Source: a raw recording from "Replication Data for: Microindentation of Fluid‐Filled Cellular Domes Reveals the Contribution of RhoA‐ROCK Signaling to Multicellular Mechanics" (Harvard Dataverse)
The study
Cultured cell monolayers form fluid-filled domes where they lift off the dish. The authors indent domes with a micro-tensiometer to probe how RhoA-ROCK signalling affects multicellular mechanics. Cell type and species are not stated; a lab sheet suggests iPSC-derived choroid-plexus-like epithelium (inferred).

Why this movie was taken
It belongs to a permeability assay with 4 kDa dextran, in which nine fields were each recorded twice at '0hr' and twice at '2hr' of Rho activation (probably Rho Activator II; dose unknown), with no untreated time-matched control. This is field 8, last of four recordings, begun 183 min after the first baseline began, with higher detector gain and possibly changed focus. Top view of live cells; one confocal plane, 4x/0.2 NA, 3.04 µm/pixel, field 3.1 mm wide, binned 2x2. Grey is 488 nm-excited fluorescence, inferred to be dextran; darker areas then hold less dye in the optical section. There is no recorded cell label; domes are not annotated and bright specks are unidentified. 15 frames, 86 s apart, over 20.0 min. Dextran and drug addition times are not recorded; no stimulus is recorded during filming. Contrast is fixed within this movie, with the brightest specks clipped, so brightness cannot be compared between movies.

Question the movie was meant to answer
At nominal 2 h of Rho activator, how is the dextran signal distributed across the monolayer, and does it change over 20 min?

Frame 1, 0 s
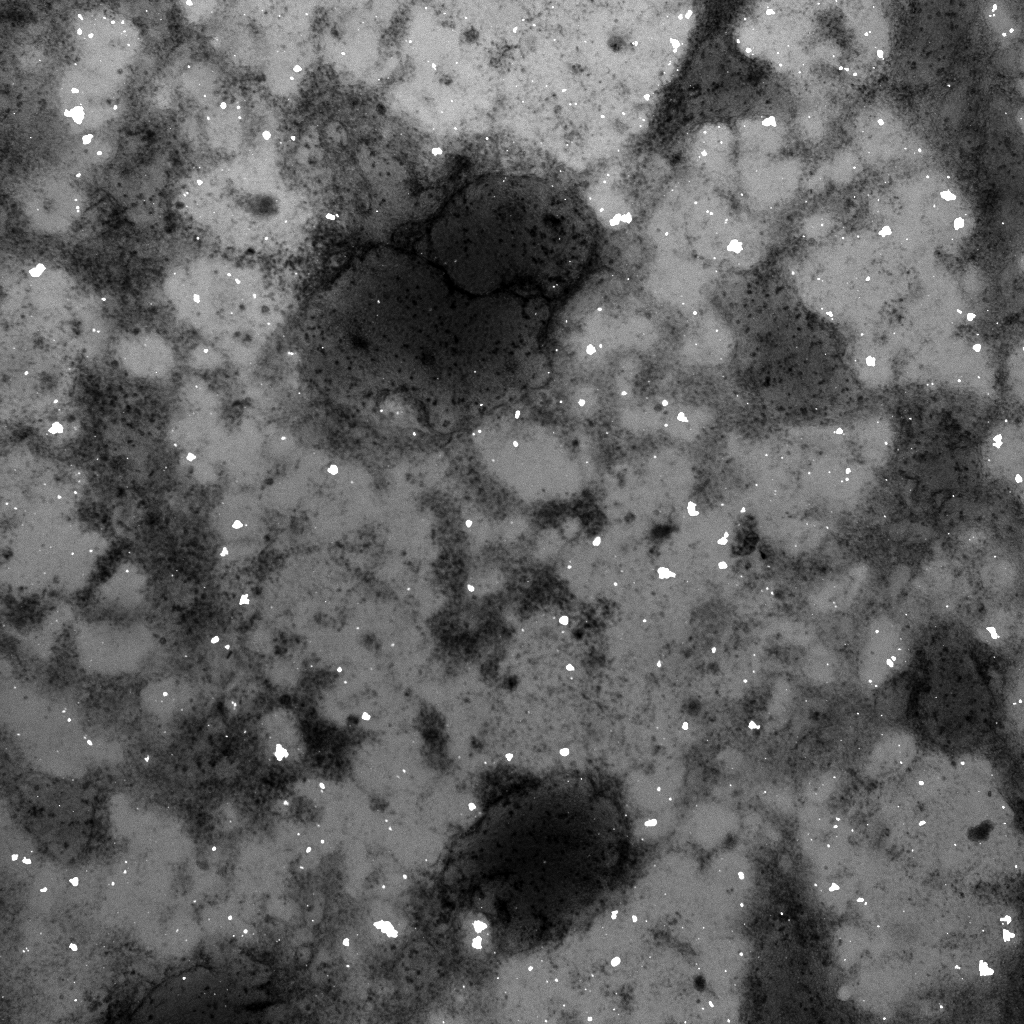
This is a cultured epithelial sheet, probably choroid-plexus-like, bathed in what is inferred to be 4 kDa fluorescent dextran. In other epithelia, domes enclose a pressurised fluid lumen that lifts the sheet [PMC10690596], and kidney cells, for example, drive fluid from apical to basal [PMC9050750]. Choroid plexus secretes the other way, across its apical face [PMC8941821], so how fluid gathers under this sheet, and which face meets the dish, is not shown. Tight junctions hold such fluid in and slow the dextran, which crosses mainly between cells. RhoA, through ROCK, drives actomyosin contraction, so activating it could tense the sheet and, if strong enough, loosen junctions. The experiment asks whether dextran then leaks through.

At nominal 2 h of activator, the dye is distributed very unevenly. Two adjoining rounded compartments, together about 1 mm across, and a separate one about 0.5 mm wide are markedly dye-poor. A smaller rounded area about 0.3 mm wide near the right edge, and one cut off by the lower margin, are nearly as poor and could also be domes. Smooth outlines and a thin, dye-poor seam between the pair suggest domes whose walls still exclude much of the dye, though thick cell layers or sheet height relative to the optical plane could look similar. Elsewhere, dye-rich patches interlock with mottled, dye-poor areas, probably fluid pools among cell-dense or raised tissue. The cell-sized dye-poor dots may be individual cells. A single frame cannot separate an intact barrier from slow filling, nor attribute the pattern to Rho.

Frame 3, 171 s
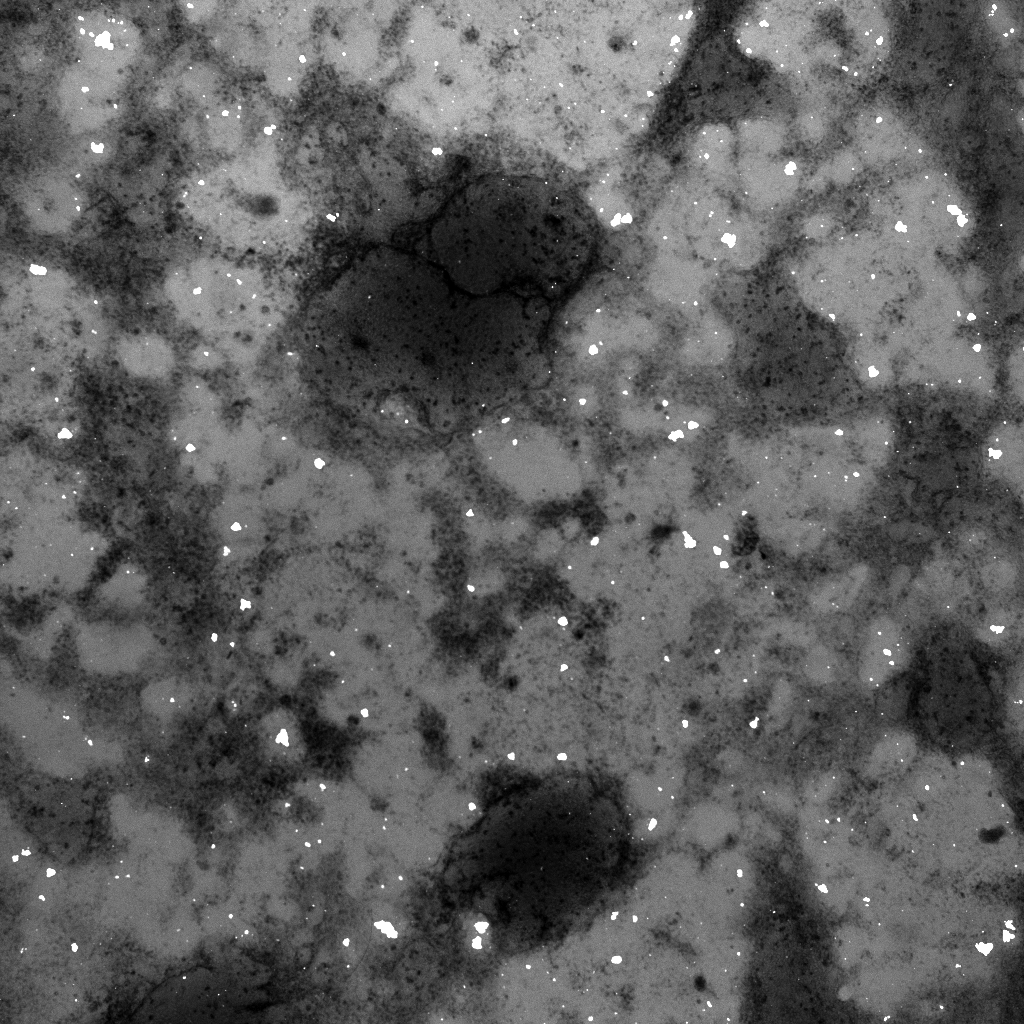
Over these three minutes the epithelium holds its dye pattern: the adjoining pair and the separate compartment stay dye-poor with sharp margins, and none visibly fills, collapses or changes outline. Free 4 kDa dextran should diffuse roughly 0.3 mm in this time, so a wide-open wall should have let dye spread well into them. The persistence therefore favours restricted exchange, although displacement of dye by tissue, or a wall with the same dye level on both sides, would also look steady.

The fluid is less still. Several bright particles travel, one by about 0.2 mm, while others stay put, and their directions differ, which rules out stage drift. Particles this large diffuse far too slowly, so currents probably carry loose debris or dye aggregates while others remain stuck to the sheet. A dye-poor clump also shifts by about 35 µm, probably loosely attached cells. Neither movement is evidence of a Rho response.

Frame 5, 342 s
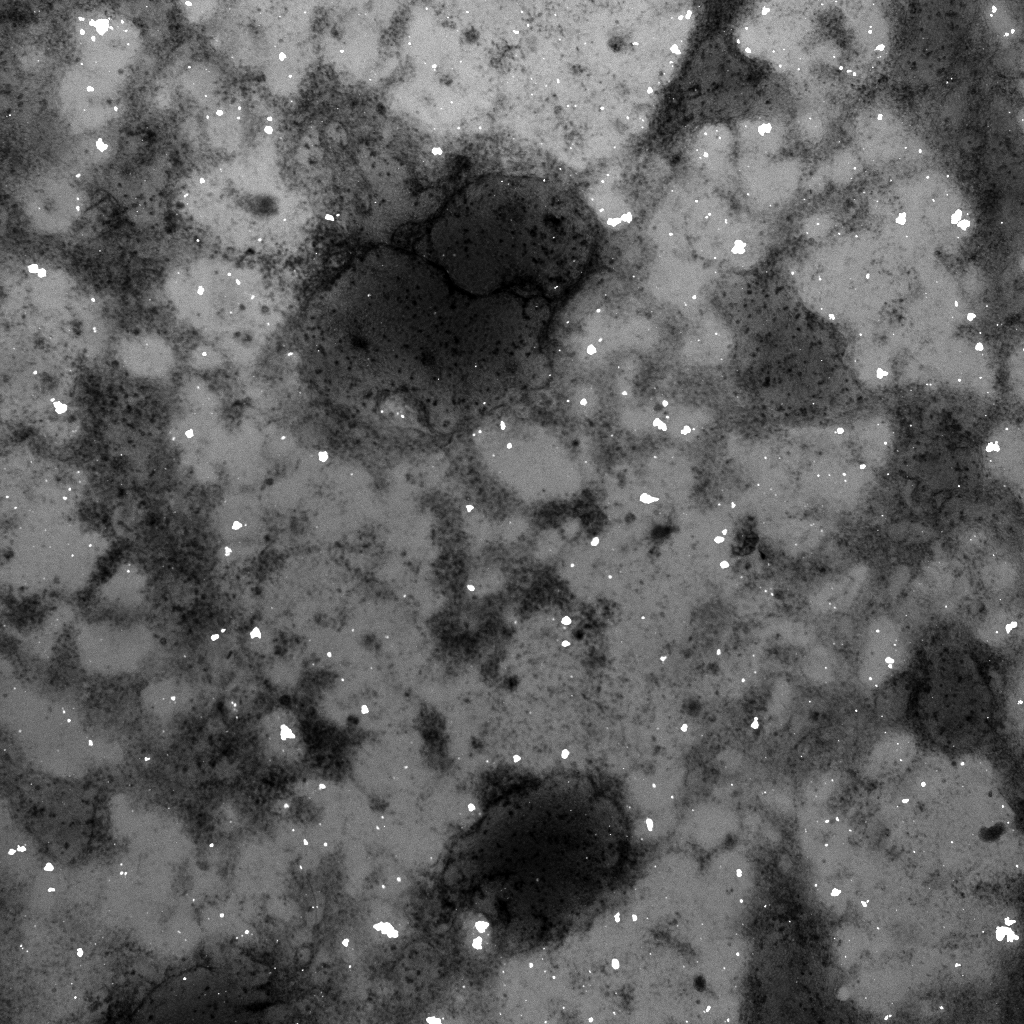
The dome-like compartments still exchange little visible dextran with the fluid around them, and the sheet stays mechanically quiet. All three keep their dye-poor interiors and sharp margins, and the seam between the adjoining pair keeps its course. Since the start, free 4 kDa dextran could have diffused roughly 0.4 mm, close to the separate compartment's width, so persistence weakens the idea of freely open walls but does not exclude slow leakage or tissue displacing dye. The cell-sized dots also hold their places, so any RhoA-driven tension is not visibly pulling cells inward or shrinking the domes. Steady tension would not show here.

The fluid keeps moving: one particle in the central dye-rich area travels about 0.17 mm, faster in the second half, probably carried by local currents. Near the culture's lower right, another drifts about 70 µm until it meets its neighbour and they appear as one clump, perhaps sticking or merely overlapping. The dye-poor clump tilts nearly in place, as a tethered cell cluster might.

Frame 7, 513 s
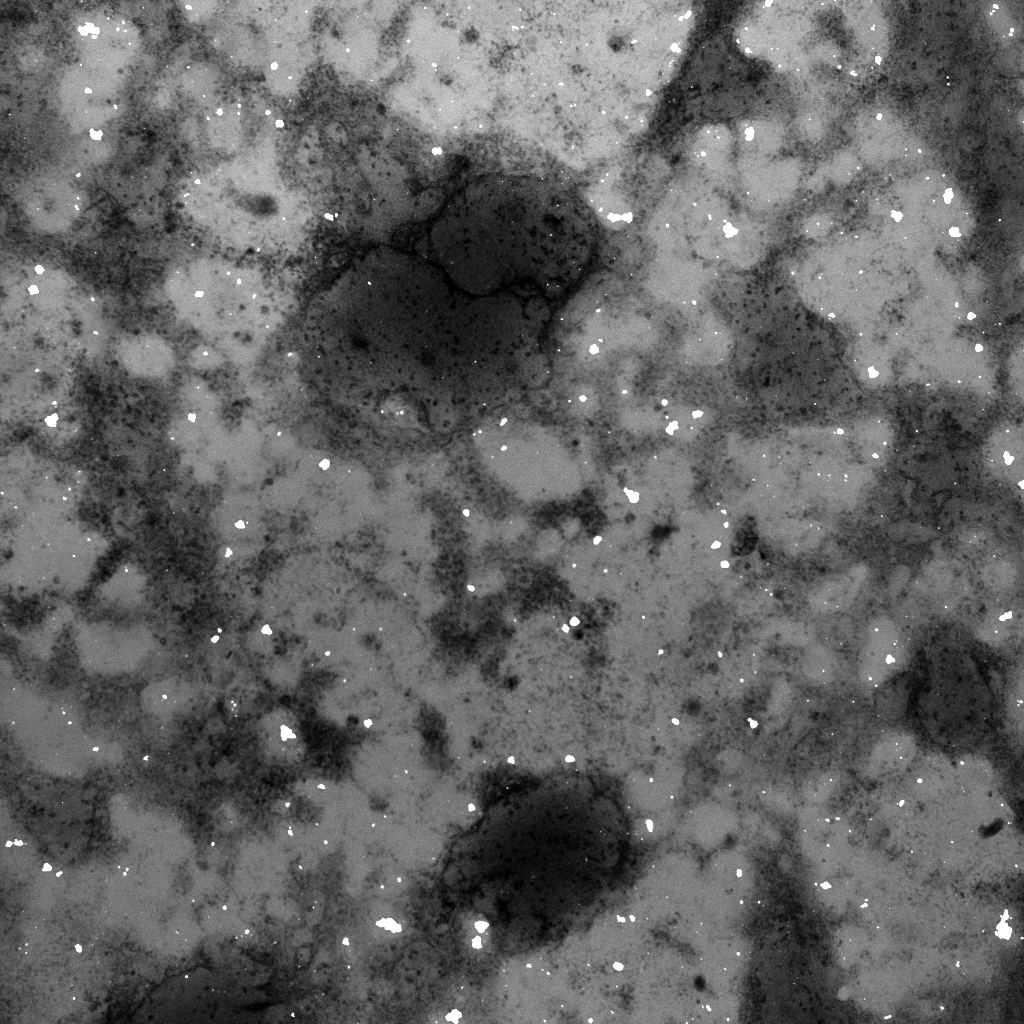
The epithelium still keeps the dye partitioned, with no sign of domes collapsing or being pulled in. The adjoining pair, its seam and the separate compartment keep their outlines, and the embedded cell-sized dots hold their places. The dye-poor interiors are not perfectly constant, however: since recording began their signal has risen about 6–9% relative to the surrounding pools. Other dye-poor tissue has risen by about 3–7%, so this could be slow dextran entry into domes and tissue alike, or growing haze or detector background, rather than a dome leaking. Free 4 kDa dextran could by now have spread about 0.5 mm, roughly the separate compartment's width, so a wide-open wall is harder to reconcile with these margins. However, the ordinary patch edges stay equally sharp, as expected wherever tissue simply displaces dye. Sharpness alone therefore cannot prove a junctional barrier.

The fluid's motion is local and unsteady. Two neighbouring particles right of the adjoining pair's lower edge drift about 30 µm one way, then turn back by about 70 µm each, while another just below them keeps drifting the opposite way. A touching pair near the right edge separates. Weak local eddies probably carry them, with no link to Rho shown.

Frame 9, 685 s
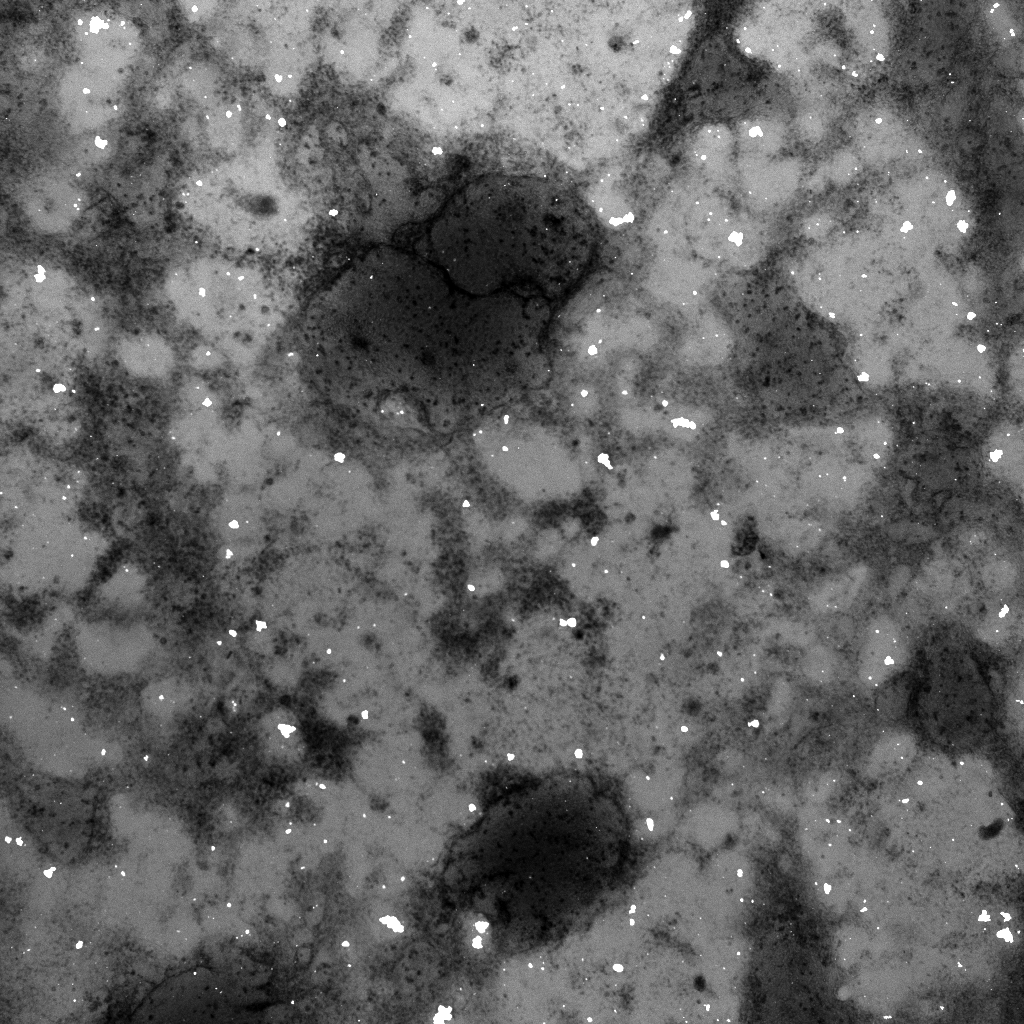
The epithelium still shows no abrupt filling, collapse or contraction of its dome-like compartments. All three remain dye-poor and keep their margins and embedded cell-sized dots, and the seam between the adjoining pair does not move. More than eleven minutes without a visible change in the pattern argues further against rapid exchange, but leaves slow leakage or dye displaced by tissue possible.

The fluid continues to rearrange loose material. The two neighbouring particles beside the adjoining pair close almost to contact by 599 s, one drifting about 30 µm and the other nearly 20 µm toward it, and by 685 s they form one elongated clump, perhaps stuck or simply overlapping. The particle just below them travels about 130 µm up and leftward, slightly more slowly in the second half. Near the lower right, a clump, probably the one noted at 342 s, comes apart by 599 s, so that meeting was more likely overlap or weak contact than firm sticking. These motions fit weak local currents over a stationary sheet and say nothing about Rho-driven tension.

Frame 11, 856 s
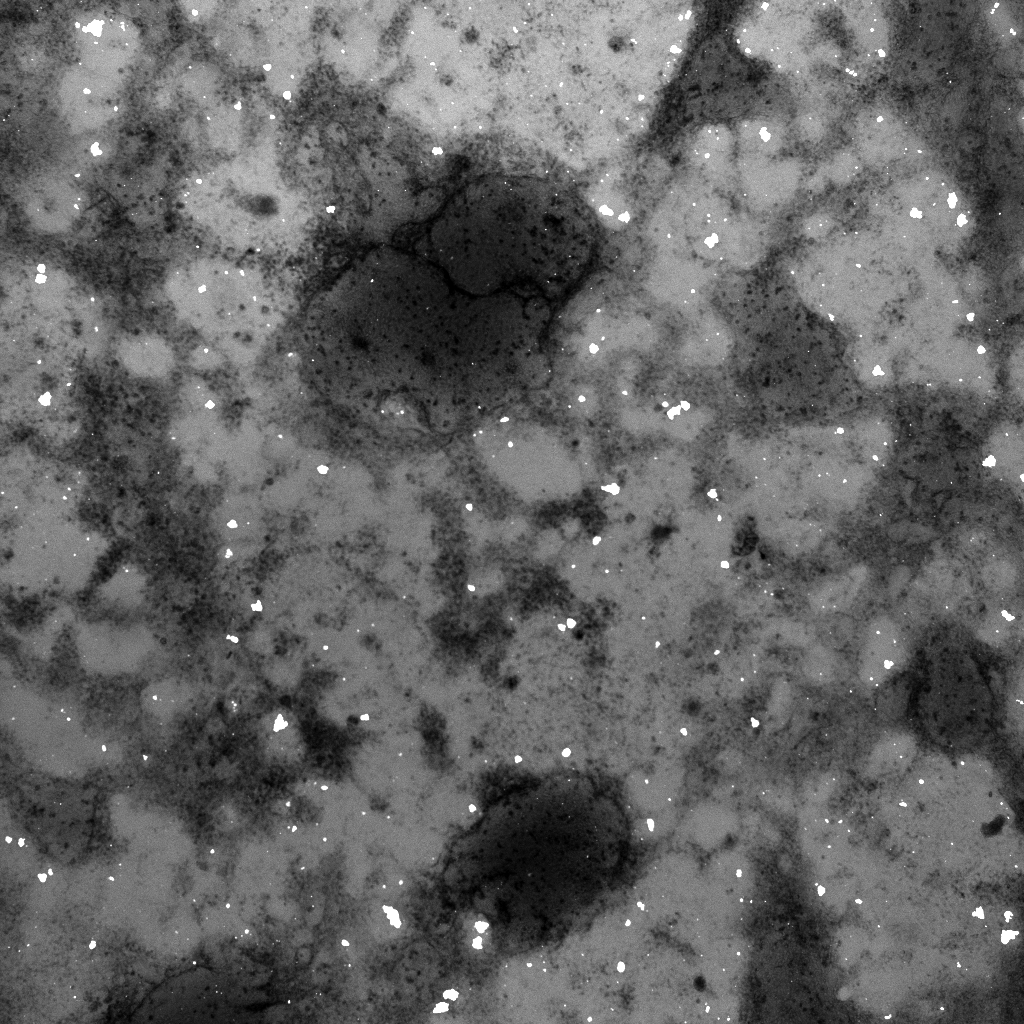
The epithelium remains mechanically quiet and its dye-poor compartments show no visible filling. The adjoining pair, its seam and the separate compartment keep their outlines, and their embedded cell-sized dots do not converge, so no dome leaks suddenly, deflates or contracts. In the time recorded, free 4 kDa dextran could have spread nearly 0.7 mm, more than the separate compartment's width. Quick exchange through an open wall is increasingly unlikely, but slow leakage and tissue displacing dye both still fit.

The fluid keeps shifting loose material in unsteady, local ways. One particle below the adjoining pair's right side moves about 75 µm by 770 s, then nearly stops, while another farther right drifts about 70 µm leftward, mostly in the second half. A clump touching the smaller dome's right margin splits by 856 s. The elongated clump noted earlier folds and becomes two-lobed but stays together, suggesting a loose attachment. Such uncoordinated motion fits weak currents better than tension in the sheet.

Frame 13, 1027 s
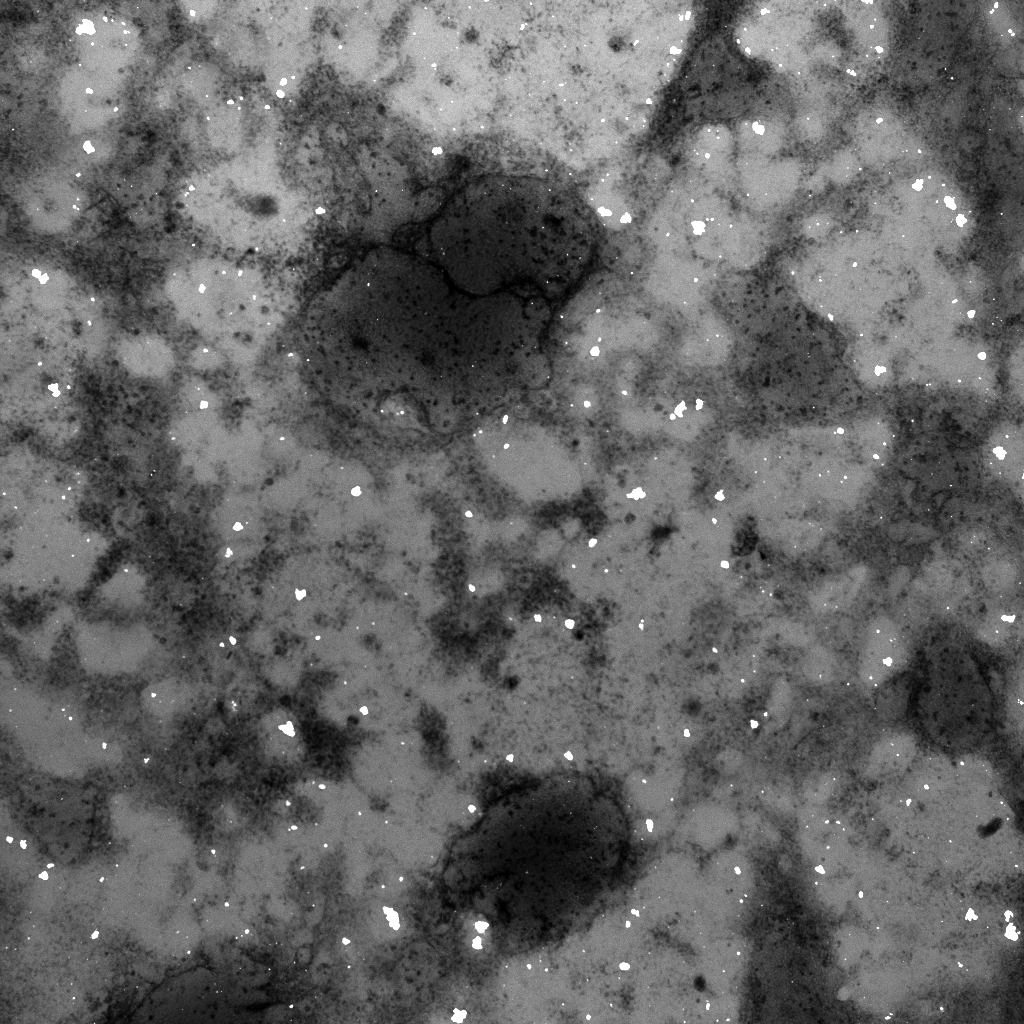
The epithelium stays partitioned and mechanically quiet at 17 min. The three dome-like compartments remain dye-poor and keep their outlines, the seam between the adjoining pair holds its course, and the embedded cell-sized dots do not converge. This extends the case against a sudden leak or active contraction, but still cannot separate a tight barrier from slow leakage or from tissue simply displacing dye.

Loose material moves, probably carried by weak currents above the sheet. Below the adjoining pair's left side, two particles travel about 120–140 µm rightward, one angling down and the other up, and both speed up in the second half. Another, below the pair's right side, moves about 80 µm and slows instead. The dye-poor clump near the right edge pivots nearly in place, as if still tethered. The two-lobed clump has now separated, so its lobes were at most weakly attached. A small particle beside it, fixed since the start, shifts by about 45 µm by 941 s, after the clump drifts up close to it. It had probably been stuck lightly to the sheet and was knocked or dragged loose, so a stationary particle is not necessarily held firmly.

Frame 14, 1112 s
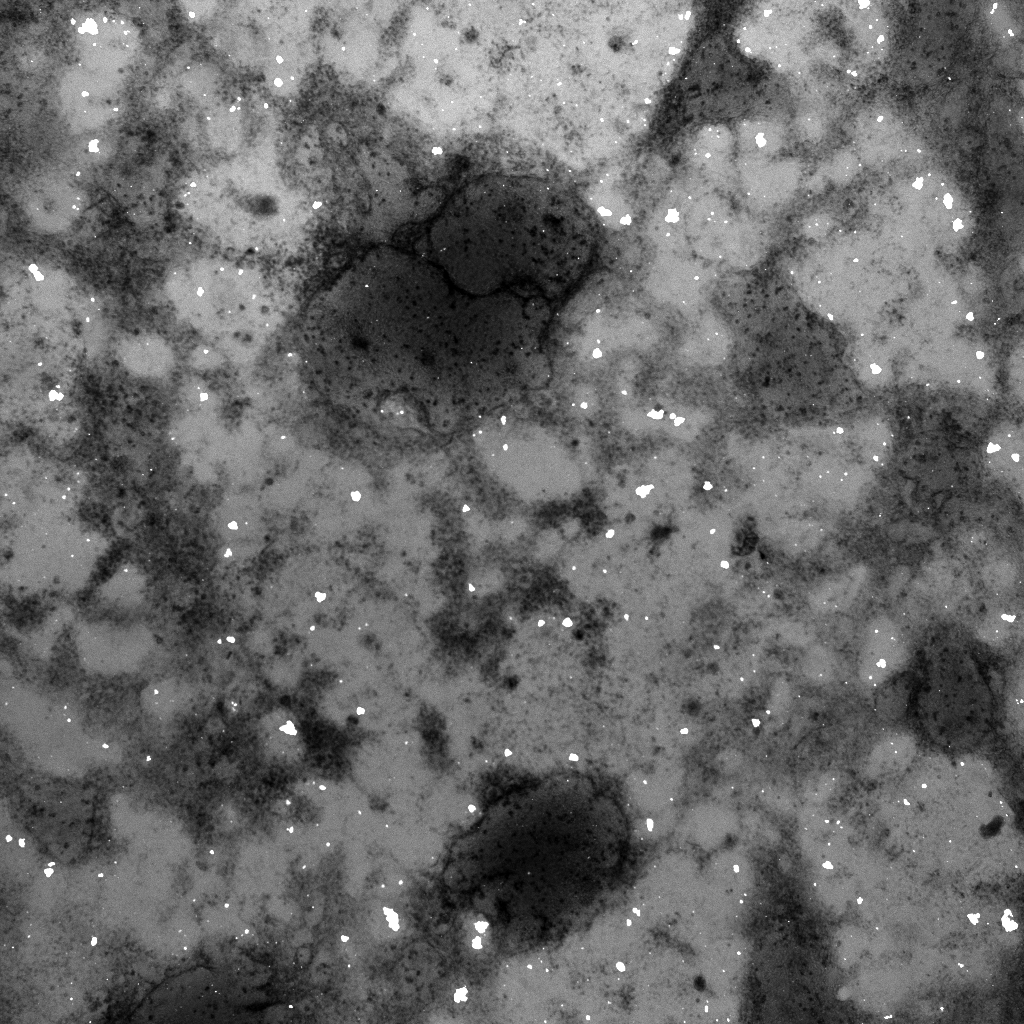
The epithelium still shows no sign of a barrier failing or of tissue contracting. The adjoining domes, their seam and the separate compartment stay dye-poor with unchanged margins at 18.5 min, which adds little beyond ruling out a sudden leak in this interval.

The loose material is more informative. Right of the adjoining pair, a particle and, lower down, a small cluster drift about 65–85 µm leftward, roughly 1 µm/s. Below the pair, two particles move about 60 µm rightward. Opposite drift in neighbouring regions supports weak circulating currents, probably thermal, rather than one flow or a contracting sheet.

The cluster slides up against a cell-sized dot that holds its place, so the drifting material is not tied to the tissue there. Two specks in the small dye-rich pocket at the larger dome's lower margin also stay fixed, probably stuck to cells or sheltered in a fold. None of this bears on Rho signalling.

